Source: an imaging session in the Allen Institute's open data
# Inhibition in the visual cortex of a mouse that fidgets but never runs

In a still mouse, the inhibitory neurons of primary visual cortex answered a quarter-second flash with three beats. The first came as the grating appeared and the second just after it vanished. The third came a quarter of a second later, when the screen was blank. When the mouse began shuffling on its wheel, that echo disappeared, and most of the cells became far more active than a single flash made them.

This mouse never ran, and it was barely performing its task. The session therefore shows inhibitory cells largely free of two influences that usually dominate such recordings, locomotion and skilled responding. Very small movements of the wheel marked a switch in the network's state. The deeper cells meanwhile reported the stimulus accurately, although the animal made little use of it. And some cells reached their highest sustained activity of the hour only after the flashes had stopped.

## The circuit and the experiment

Cortical inhibitory neurons come in several families. Parvalbumin cells follow local excitation and inhibit the cell bodies of pyramidal neurons. Somatostatin cells inhibit their dendrites. VIP cells, concentrated in the upper layers, mainly inhibit other inhibitory cells. Layer 1 has its own sparse population, lying among axons from distant brain areas.

In this four-month-old male mouse, the calcium indicator jGCaMP8s was targeted to all these families. No cell's family is known, so every assignment below is a guess. Eight planes were imaged about 11 times a second for an hour. After likely duplicates and cells at the image edge were set aside, 515 remained: 57 in layer 1 (54 µm deep), 239 "upper" cells (106–192 µm) and 219 "deep" cells (240–310 µm, roughly lower layer 2/3). Activity is given as the percentage change in fluorescence, ΔF/F.

The mouse was at an early stage of change-detection training. A grating appeared for 250 ms every 750 ms, 4,803 times in all, and turned by 90° on 326 occasions. A prompt lick after a turn earned water. The mouse caught 15 of 295 scored changes (5.1%), not reliably more than its 3.2% chance of licking after a comparable unchanged flash (p = 0.09). The other 31 changes came with free water. Neural responses held their timing all hour, but began so soon after the recorded flash times that the latencies below may all be a few tens of milliseconds too short.

## 1. Most of the network is recruited when the mouse shuffles in place

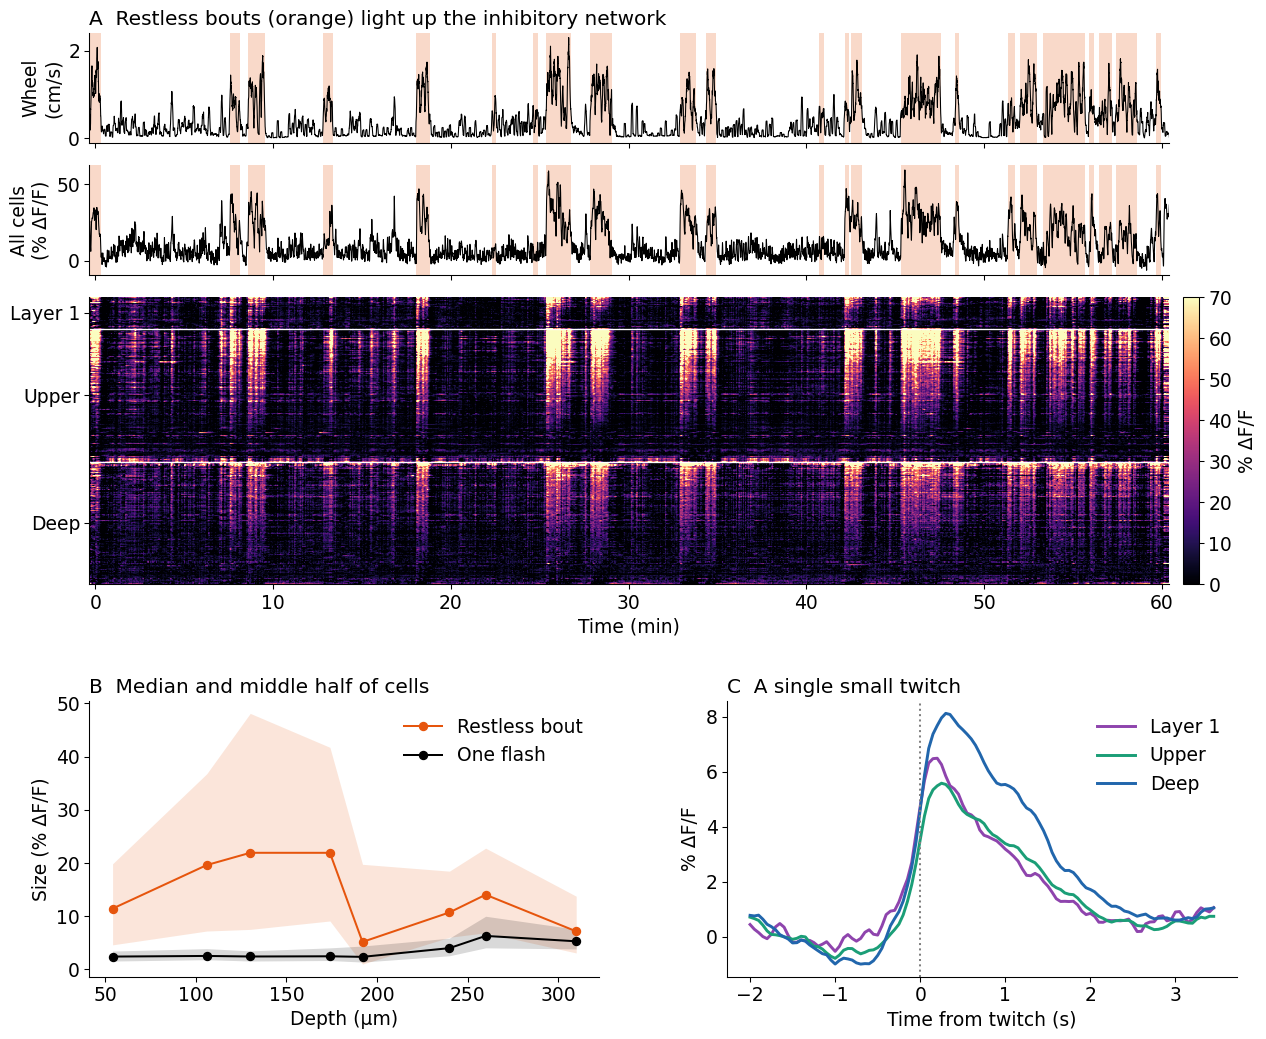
The wheel ended the hour about a metre behind where it started. In 23 restless bouts, typically 36 s long, the mouse rocked it back and forth at an average of just 0.9 cm/s. These bouts filled 29% of the session. For 56% the mouse was still, apart from brief twitches. It licked about nine times a minute in either state.

During restless bouts, 85% of cells became more active and only 3% less, judged against time-shifted records of the bouts. The median cell rose by 13% ΔF/F, whereas its swing over one flash cycle was 3.5%. The population average followed wheel movement with a correlation of 0.80 (panel A). Cells between 106 and 174 µm rose most, by 20–22%, and those at 310 µm by 7%. The gradient was uneven: the plane at 192 µm, where the cells were dimmest, gave less than 10% (panel B).

Even a single twitch involved nearly the whole network. Twitches came about every 7 s during stillness and moved the wheel by 3–4 mm. Across 165 twitches with no lick or reward nearby, 90% of cells rose, by a median of 4.9% (panel C). Here the depth order reversed, with deep cells responding more than upper cells (6.2% against 4.1%).

Movement of the brain under the microscope is an unlikely cause. Cells began rising about 0.2 s before the twitch registered, and rose equally whether the wheel first went forward or backward. Each cell's response to bouts was stable between the two halves of the session (r = 0.95). When the glow of the surrounding axons and dendrites, the neuropil, was subtracted in full, 75% of cells still rose.

Other work shows that acetylcholine from the basal forebrain recruits VIP and layer 1 cells when the cortex is strongly activated (Alitto and Dan, 2013). That would fit the large, sustained rise in the upper cells. The brief twitch response of deep cells may instead follow a burst of local excitation. Neither the pupil nor the rest of the body could be examined, so movement and the arousal that accompanies it cannot be separated.

## 2. In stillness, each flash leaves an echo

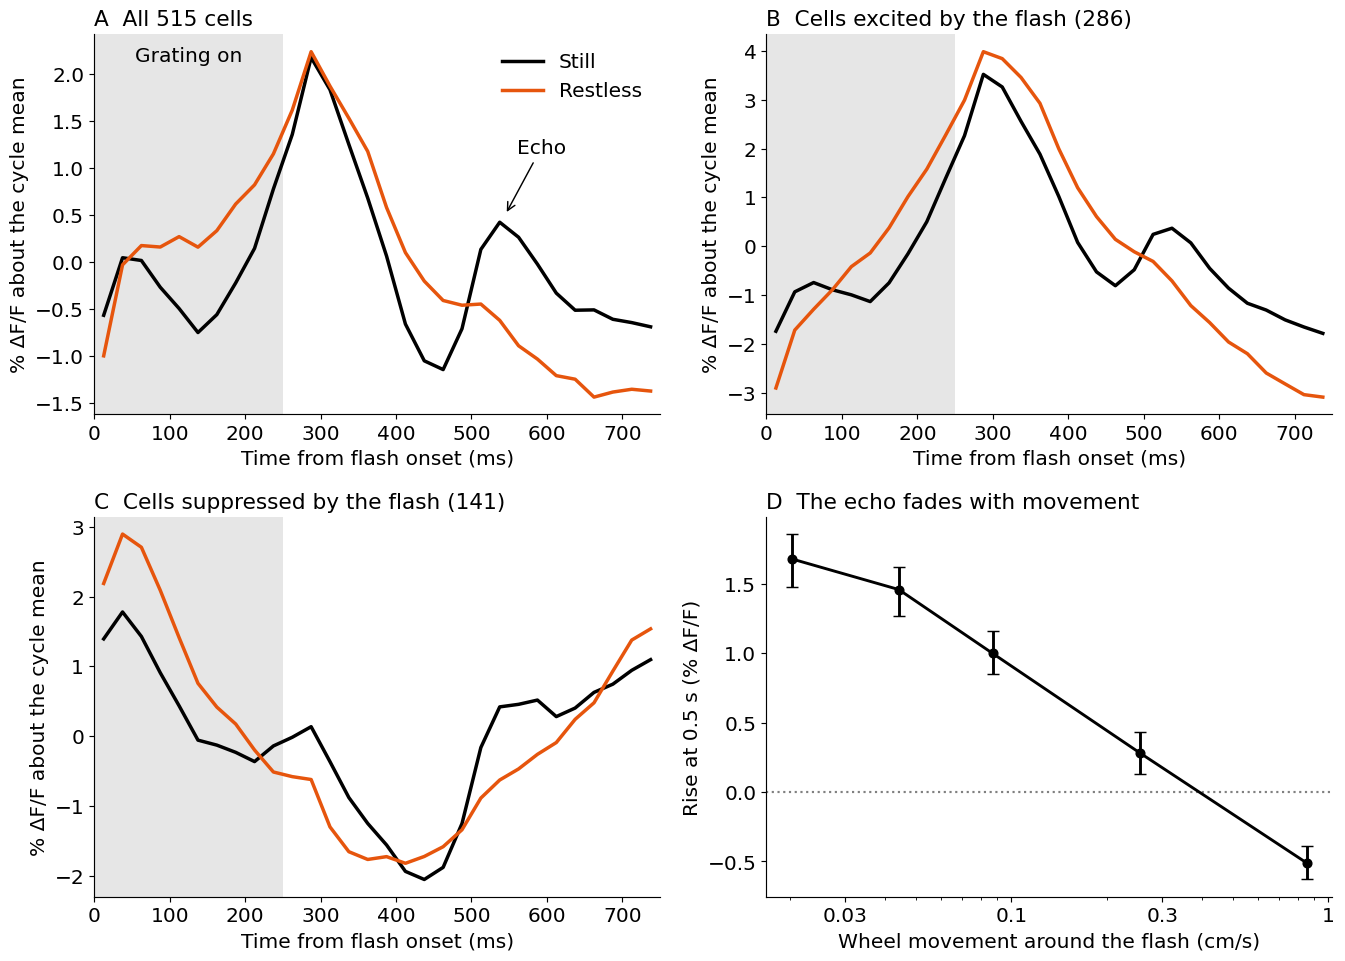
During stillness the population response peaked three times, about 40, 290 and 540 ms after flash onset (panel A). A trough preceded both later peaks. In restless bouts the main peak stayed at 290 ms, but the troughs filled in and the third peak was lost.

The echo can be measured as the rise between the tenth of a second before the half-second mark and the tenth after it. It was +1.14% in stillness (95% interval 1.02 to 1.25) and −0.43% in restless bouts. It was much the same size in layer 1, upper and deep cells (1.1–1.2%), although their main flash responses differed twofold. A reliable rise appeared in 57% of cells during stillness and in 12% during restlessness. With equal numbers of flashes, the still figure was 47%.

The echo faded steadily with movement (panel D). It was largest, 1.7%, when the wheel was most nearly motionless, and was almost gone at a few millimetres per second. The difference between states held for all four gratings and in each quarter of the session, although the echo weakened in the last quarter. Neuropil carried the echo too, but 44% of cells kept it after full subtraction. It needed no run of identical flashes, since it already followed the first flash of a changed grating.

The echo was timed from the grating's disappearance. Some flashes happened to last 233 or 267 ms instead of 250. That extra 33 ms delayed the second peak by 32 ms and the echo by 36 ms, and left the first peak in place. The three beats were therefore evenly spaced only because the flash lasted as long as the echo's own quarter-second delay.

Visual stimuli are known to evoke 3–5 Hz oscillations in mouse visual cortex (Einstein and colleagues, 2017), and such rhythms have been tied to the loop between thalamus and cortex (Nestvogel and McCormick, 2022). Similar oscillations emerge as a grating becomes familiar (Gao and colleagues, 2021), although they have been seen in aroused and moving mice as well as still ones. A plausible mechanism here is a pause followed by a rebound, which a quiet thalamus and cortex permit and arousal weakens. A shared input would explain why cells with opposite responses to the flash showed the same beat (panels B and C).

Beyond the part locked to the flashes, however, deep cells showed little 4 Hz rhythm in either state. The session establishes a single state-dependent rebound after each flash, not a self-sustaining oscillation.

## 3. Cells that the flash suppresses are the ones that rise most in restlessness

With thousands of repeats, some trace of the flash cycle was detectable in 96% of cells. None passed the same test at a slightly wrong flash period. The cells fell mainly into two groups. The flash excited 286 (56%), which peaked just after it ended. It suppressed 141 (27%), which bottomed out near 400 ms and then climbed through the blank until the next flash cut them off.

Excited cells made up 68% of the deep population but 47% of the upper one. Suppressed cells were commoner above (34%) than below (19%). They also rose three times as much in restless bouts, a median of 27% against 9% for excited cells, and at least twice as much among cells of similar brightness. The difference was sharpest among upper cells, at 32% against 8%. It held among deep cells but not in layer 1. The suppressed cells' climb through the blank persisted during restlessness, when the echo had gone.

This combination resembles VIP cells, which are driven by locomotion and suppressed by high-contrast gratings (Millman and colleagues, 2020). VIP cells also ramp up between familiar images in mice trained on this task (Garrett and colleagues, 2020). If these are the same cells, the ramp does not require competent performance. It may simply be recovery from inhibition by the flash-excited cells, with no expectation involved.

The size of the suppressed group is uncertain, because neuropil brightens just when these cells dim. They made up 10% of cells with no correction for it and 39% with full subtraction. Either way, they rose far more than excited cells in restless bouts.

## 4. Deep cells signal the changes that the mouse misses

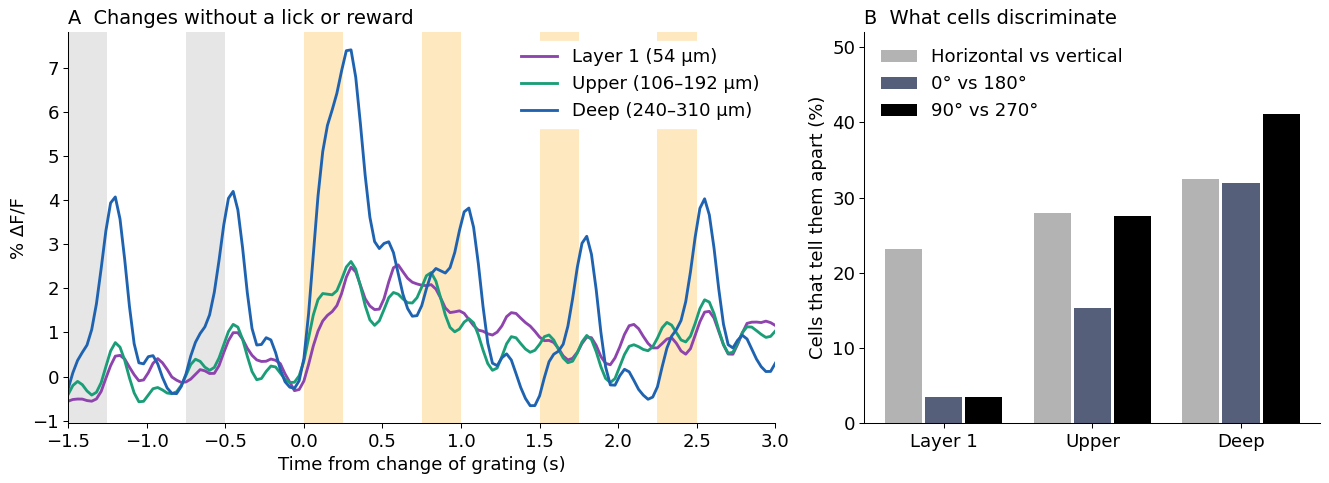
On 276 changes the mouse neither licked nor received water, and its wheel movement did not increase. The deep cells responded all the same (panel A). While the changed grating was on the screen they rose by 5.3%, against 1.7% for the preceding flash and 1.7% on sham trials with no change. The enhancement was reliable in 49% of deep cells, 22% of upper cells and 14% of layer 1 cells. Only two cells responded less. The same comparison between two unchanged flashes picked out none. Neuropil shared the signal, and subtracting it in full left 27%, 14% and 9% of cells enhanced.

The enhancement lasted one flash. It also stood out more when the mouse was still. Deep cells then gave 0.6% during a repeated grating and 4.5% during a changed one. In restless bouts they gave 3.6% and 6.7%. The early response to both was thus larger in restlessness, while the extra response to a change stayed at 3–4%.

The simplest mechanism is adaptation. Inputs driven by the repeated grating weaken, and a turned grating reaches fresh ones. No prediction or reward learning is needed to explain the result. Whatever kept this mouse from responding, its visual cortex was registering the changes.

## 5. The cells distinguish gratings that the task treats as alike

The four gratings were set at 0°, 90°, 180° and 270°. A grating and its half-turned copy have the same orientation and presumably differ only in where the light and dark bars fall. The task never switched directly between them, so the mouse had no reason to tell them apart.

The inhibitory cells did, about as often as they registered orientation. Among all cells, 18% separated 0° from 180° and 29% separated 90° from 270°, while 26% separated horizontal from vertical. At least one half-turned pair was distinguished by 52% of deep cells and 33% of upper cells. In layer 1 only 4% of cells separated each pair, although 23% registered orientation (panel B above).

The population's activity on a single flash identified which of the four gratings was showing 95% of the time, on held-out stretches of the session where chance was 25%. Equal-sized groups of 57 cells scored 56% in layer 1, 64% in the upper group and 80% in the deep group. Restlessness made little difference (92%, against 96% in stillness). Part of this accuracy was carried over from earlier repeats, since activity in the blank just before a flash already scored 83%. The rise evoked by the flash itself scored 73%.

Inhibitory cells are usually described as broadly tuned, and here too a cell that responded strongly to one grating tended to respond strongly to all. But broad tuning did not erase the difference between half-turned copies. Deep cells probably pool inputs from a patch of visual space small enough for a bright bar and a dark bar to have different effects. Layer 1 cells may pool more widely, although their weaker responses also make selectivity harder to detect.

## 6. When the flashes stop, one cell in five reaches its record

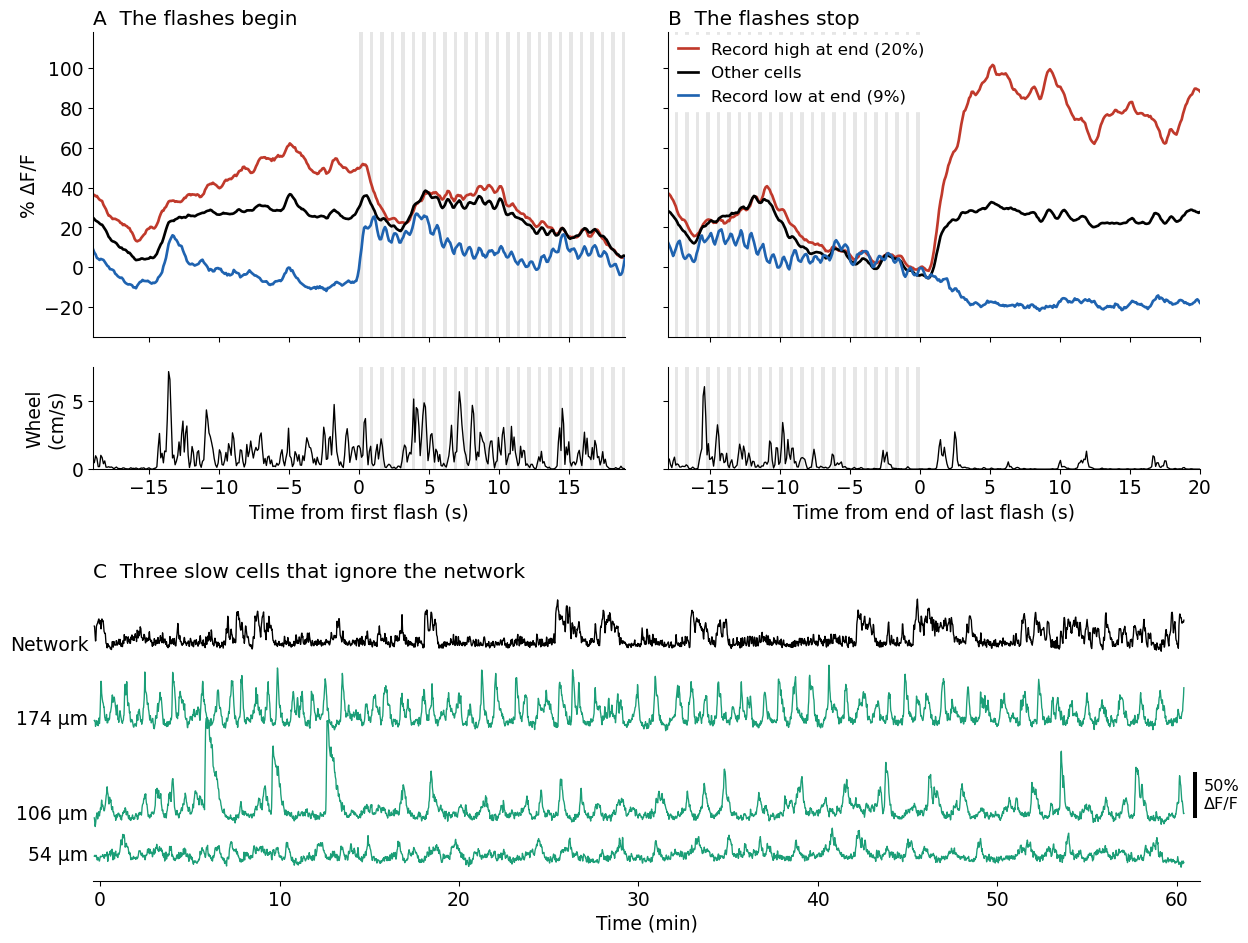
The recording continued for 20 s after the last flash. About a second into this period the network surged, and the mouse jerked the wheel twice. The wheel then went nearly quiet, averaging 0.13 cm/s, but the cells stayed active until the recording ended (panel B).

Over the last 18 s, 20% of cells were more active than in any equally long stretch of the task. One vigorous restless bout, 25 minutes in, had set about as many records within the task. What marked out the ending was the quiet wheel and the size of the margin: cells typically beat their previous best by 30%, against 7% in that bout. The record-setting cells averaged 82% ΔF/F, compared with 22% during restless bouts. Layer 1 as a whole reached 50%, against 18% in bouts, while the deep population only matched its usual restless level.

Another 9% of cells, nearly all of them excited by the flash, fell to a record low. Without neuropil correction they merely stayed near their resting level while the rest surged.

The start of the session offers an independent check (panel A). The mouse was equally restless just before and just after the first flash. Yet when the flashes began, the record-high cells dropped from 47% to 32% and the record-low cells rose from −3% to 12%. The others barely changed.

The flash train therefore seems to hold some inhibitory cells down continuously, while keeping others up. This slow effect differs from suppression by single flashes. Cells suppressed flash by flash were about as likely to set a record as excited cells (22% against 19%). A plausible account is that the end of the train both aroused the mouse and removed a standing inhibition. It happened only once, however, and any other event at the end of the task could have contributed.

## 7. Activity is dense and shared, with two kinds of exception

Most cells fluctuated continuously and together. From second to second, the median pair had a correlation of 0.37, or about 0.2 within stillness alone or after full neuropil subtraction. Cells in other planes predicted 68% of a typical cell's variance in held-out data. This fits a population that draws on common local excitation and common arousal signals.

Sparse activity was largely confined to layer 1. Nine of its 57 cells had traces dominated by rare, large events, compared with two upper cells and no deep cells. Each of the nine produced 14–32 such events in the hour. A typical event doubled the cell's fluorescence and lasted 3.6 s, and 76% of them fell within restless bouts. These cells may have a high threshold that only peaks of arousal cross.

Cells indifferent to everything were rare. Only 21 showed no locking to the flashes, and 13 of those followed the mouse's state. Nine of the 21 belonged to an odd set of about 17 slow cells that were almost independent of the network and of one another (median pair correlation 0.03). Many of these produced calcium waves 10–45 s wide. One pulsed 73 times, about every 48 s, straight through stillness and restlessness (panel C above).

Such waves suggest calcium released from internal stores more than synaptically driven firing. The slow cells were also small, about 90 µm² in cross-section against 145 µm² for the rest, and several were crescents that seemed to wrap small blood vessels. They may be vessel-wall cells such as pericytes, or unhealthy neurons, and should not be taken for a new inhibitory type.

## What this session adds

In this one mouse, "not running" covered two very different conditions of the inhibitory circuit. In stillness, activity was low, a changed grating stood out sharply, and each flash left a rebound at every depth. With a little shuffling, the rebound vanished and the upper, flash-suppressed cells became strongly active, while the deep cells kept their account of the stimulus. A running threshold of a few centimetres per second would have merged the two conditions. Whether the echo survives once the mouse learns to use these flashes is a question for later sessions.

